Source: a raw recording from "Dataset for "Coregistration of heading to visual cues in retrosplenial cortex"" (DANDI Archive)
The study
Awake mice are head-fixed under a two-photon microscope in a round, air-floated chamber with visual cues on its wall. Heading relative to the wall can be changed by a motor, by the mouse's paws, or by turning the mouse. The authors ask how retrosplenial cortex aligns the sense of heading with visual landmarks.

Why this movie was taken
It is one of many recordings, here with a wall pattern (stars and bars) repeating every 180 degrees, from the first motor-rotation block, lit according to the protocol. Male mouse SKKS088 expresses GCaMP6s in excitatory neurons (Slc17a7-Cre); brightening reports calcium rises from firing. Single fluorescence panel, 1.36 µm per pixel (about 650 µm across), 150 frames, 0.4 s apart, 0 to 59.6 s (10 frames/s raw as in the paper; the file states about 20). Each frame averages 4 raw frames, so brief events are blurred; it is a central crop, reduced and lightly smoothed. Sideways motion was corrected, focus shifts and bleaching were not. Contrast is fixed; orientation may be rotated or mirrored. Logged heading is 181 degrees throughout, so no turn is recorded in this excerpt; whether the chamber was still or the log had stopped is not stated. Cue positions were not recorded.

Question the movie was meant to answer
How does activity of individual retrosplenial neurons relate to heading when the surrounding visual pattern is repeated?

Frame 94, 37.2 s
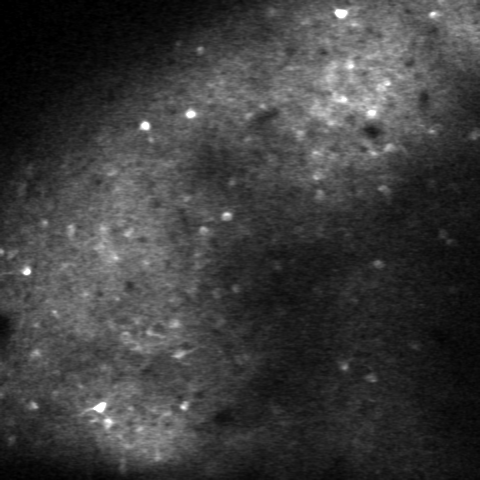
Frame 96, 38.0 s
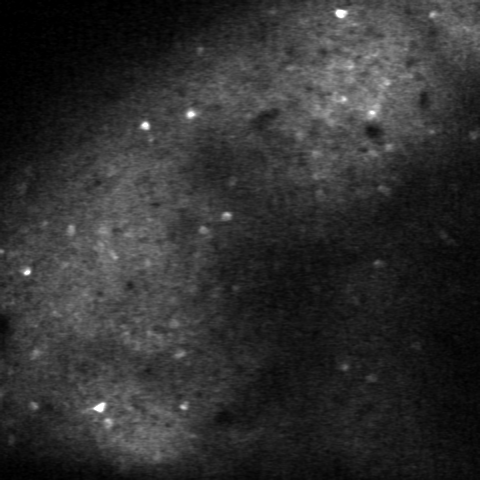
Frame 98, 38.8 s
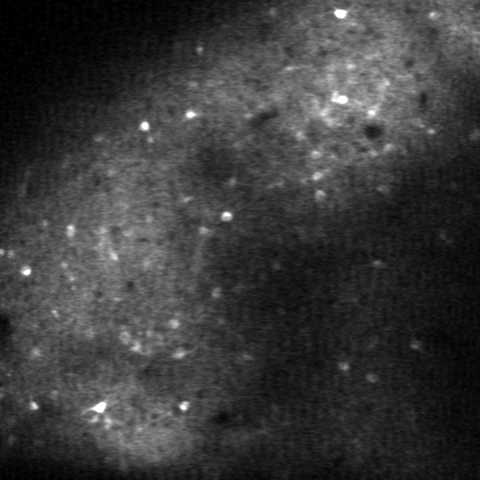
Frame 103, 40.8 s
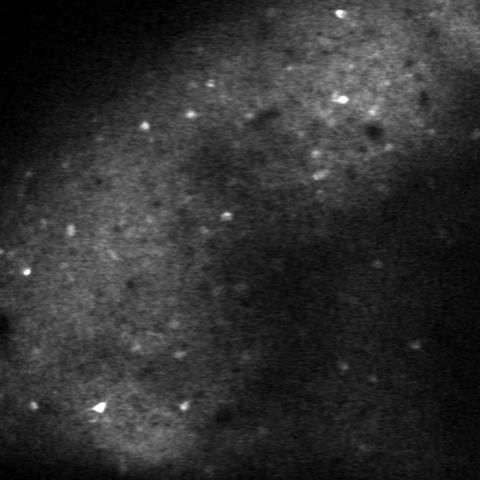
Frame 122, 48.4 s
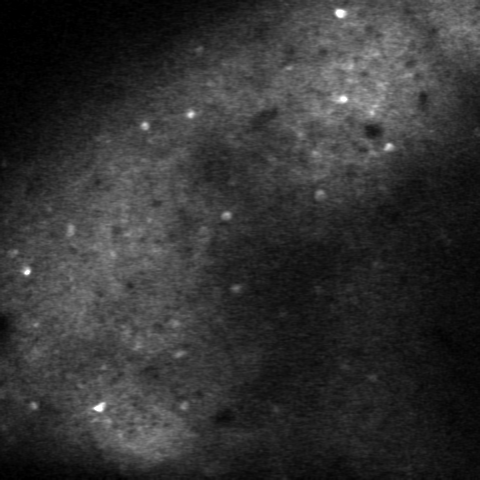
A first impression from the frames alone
The 55.6 s burst occurs while the field shows its 'quiet' set of cells, separating population firing from depth or cell-set state. Seen: at 34.0-35.6 s and 54.4 s the same widely separated somata dim together (top-margin soma, upper-edge soma, elongated cell, soma opposite the angular cell), while a small soma at the dim region's margin stays visible. At 37.2 s they return as the burst begins. At 55.6-56.4 s neuropil rises as strongly as in any burst, yet these markers stay dim, and they recover only by 57.6 s. Inference: the field has two recurring configurations, either two depths or two cell sets, and bursts usually but not always coincide with one of them. If the configuration is depth, this is a natural control showing that the burst does not need the plane change. If it is activity, two ensembles alternate and a large shared drive can arrive without switching them.

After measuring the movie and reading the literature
Biggest flash recruited few of the usual cells
In one awake mouse, the largest of 27 field-wide flashes of calcium signal in retrosplenial cortex recruited only 2 of the 18 cells that most often join such flashes, and an ordinary number of other cells, with no sign that the tissue had moved out of focus; this was seen once.

What cannot be settled comes first: there is no z-stack, no behaviour and no separate record of incoming axons, so the cause of this event is untested.

Logged heading does not change in this clip, yet the neuropil brightens in 27 brief field-wide bursts. Most large bursts favour a recurring minority of somata, among them the four markers the first reader chose. These fade before 36.8 s and again at 54-56.4 s. At 37.2 s a burst brings them back (10 of 13 habitual cells). At 55.6 s, the largest burst (+0.363), 2 of 18 respond; 1.6 s later a burst half that size recruits 8 of 16. The opposite soma follows its pre-burst decay straight through; the upper-edge soma partly rises.

The reading must be narrow. The number of cells recruited at 55.6 s is ordinary (20 of 115, median 25). Two smaller bursts recruit almost as few habitual cells (2 of 15, 3 of 19). Only 3 of 25 previously falling cells clearly kept falling. The strength of the outlier depends on the model: t -6.8 with full neuropil subtraction, -2.0 with none and log neuropil size. What survives every subtraction is composition: the recruited pattern is the least like other large bursts, 1 of 20.

Is the quiet look depth or activity? Dark nuclei and vessels keep contrast across quiet, burst and active periods, and their pattern changes at the transitions about as much as between any neighbouring frames. The same score falls with a 2-3 px shift and at a movement-like dip in another movie. The opposite soma decays over seconds and markers return abruptly. I favour activity (0.88); a small axial shift remains possible. Two discrete configurations are not supported: the state is graded.

Could the data handling produce it? Averaging four frames blurs onsets but cannot hide a GCaMP6s soma response, which lasts seconds. Rigid shifts are too small (0.25 px left). Cropping and the excerpt (600 of 1950 raw frames) limit the count, so how often such events occur is unknown. Clipping affects two markers only when bright. Light leak and stripes are excluded.

It appears in 0 of 5 other movies; in the same field an equal-sized burst recruits 42% of somata. The source-paper passages read treat neuropil as contamination. The nearest paper, on V1 neuropil, already shows coherent neuropil separable from nearby somata. What is left as new is a single retrosplenial example, a lead rather than a result.

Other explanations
Ordinary variability of burst membership: 50%, compatible with the above. For: total recruitment is normal, 29.6 and 52.8 s are almost as low in habitual cells, mutual similarity of all bursts is low (0.08-0.22). Against: 55.6 s is lowest in similarity and has the largest neuropil rise.
A different behavioural event (grooming, paw push): plausible, untestable.
Depth change: about 8%. For: widely spaced cells dim together and one goes opposite. Against: stable dark structure, seconds-long decay of the opposite soma, other somata bright throughout.
Neuropil over-subtraction: about 10% for the size of the effect. For: without subtraction the state rise is ordinary in rank (25 of 27) and the log-size t is -2.0. Against: the opposite soma falls even raw (-566) and similarity stays lowest at every subtraction.
Light leak, laser gain, stripes, duplicated frames: under 2%.

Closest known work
Nearest: PMC5519560 (opened), mouse V1 L2/3. Neuropil is coherent over at least 200 micrometres, may arise from other areas, may not modulate single units strongly, and is not the linear sum of nearby cells. Same: field-wide neuropil separable from somata. Differs: V1, mostly visual stimuli, averages. Left as new: one retrosplenial event with largest neuropil and few habitual cells.
PMC11015011 (opened), V1: ensembles include co-active and inactivated cells; visually driven, suppression inferred from faster decay, whereas here the opposite soma's decay is unaltered.
PMC4492006 (opened), rat cortex: irregular single-cell firing forms avalanches when awake; no neuropil comparison in the passages read.
PMC8376248 (abstract only), stable and transient ensembles. PMC13171287 (abstract only), strong and weak population coupling. PMC6338468 (abstract only), striatal cholinergic neuropil representing collective spiking, a counter-example to input-only readings.

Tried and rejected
Structural PC1 as a depth measure: follows the markers and unmasked cells, replaced by dark nuclei and vessels. First shift test failed on a library option, redone. Blur control: pattern score insensitive (0.80 to 0.83), mean contrast 0.824 to 0.845 at 1 px blur. Habitual cells first defined once for all bursts, which favoured a low value at 55.6 s; replaced by leave-one-out for every burst. My first wording, that most usual cells were still fading, is withdrawn: few clearly continued to fall. Decay fits of top and upper-edge somata are affected by clipping when bright, so only the opposite soma's is relied on. PMC4449271 was not in the open collection.

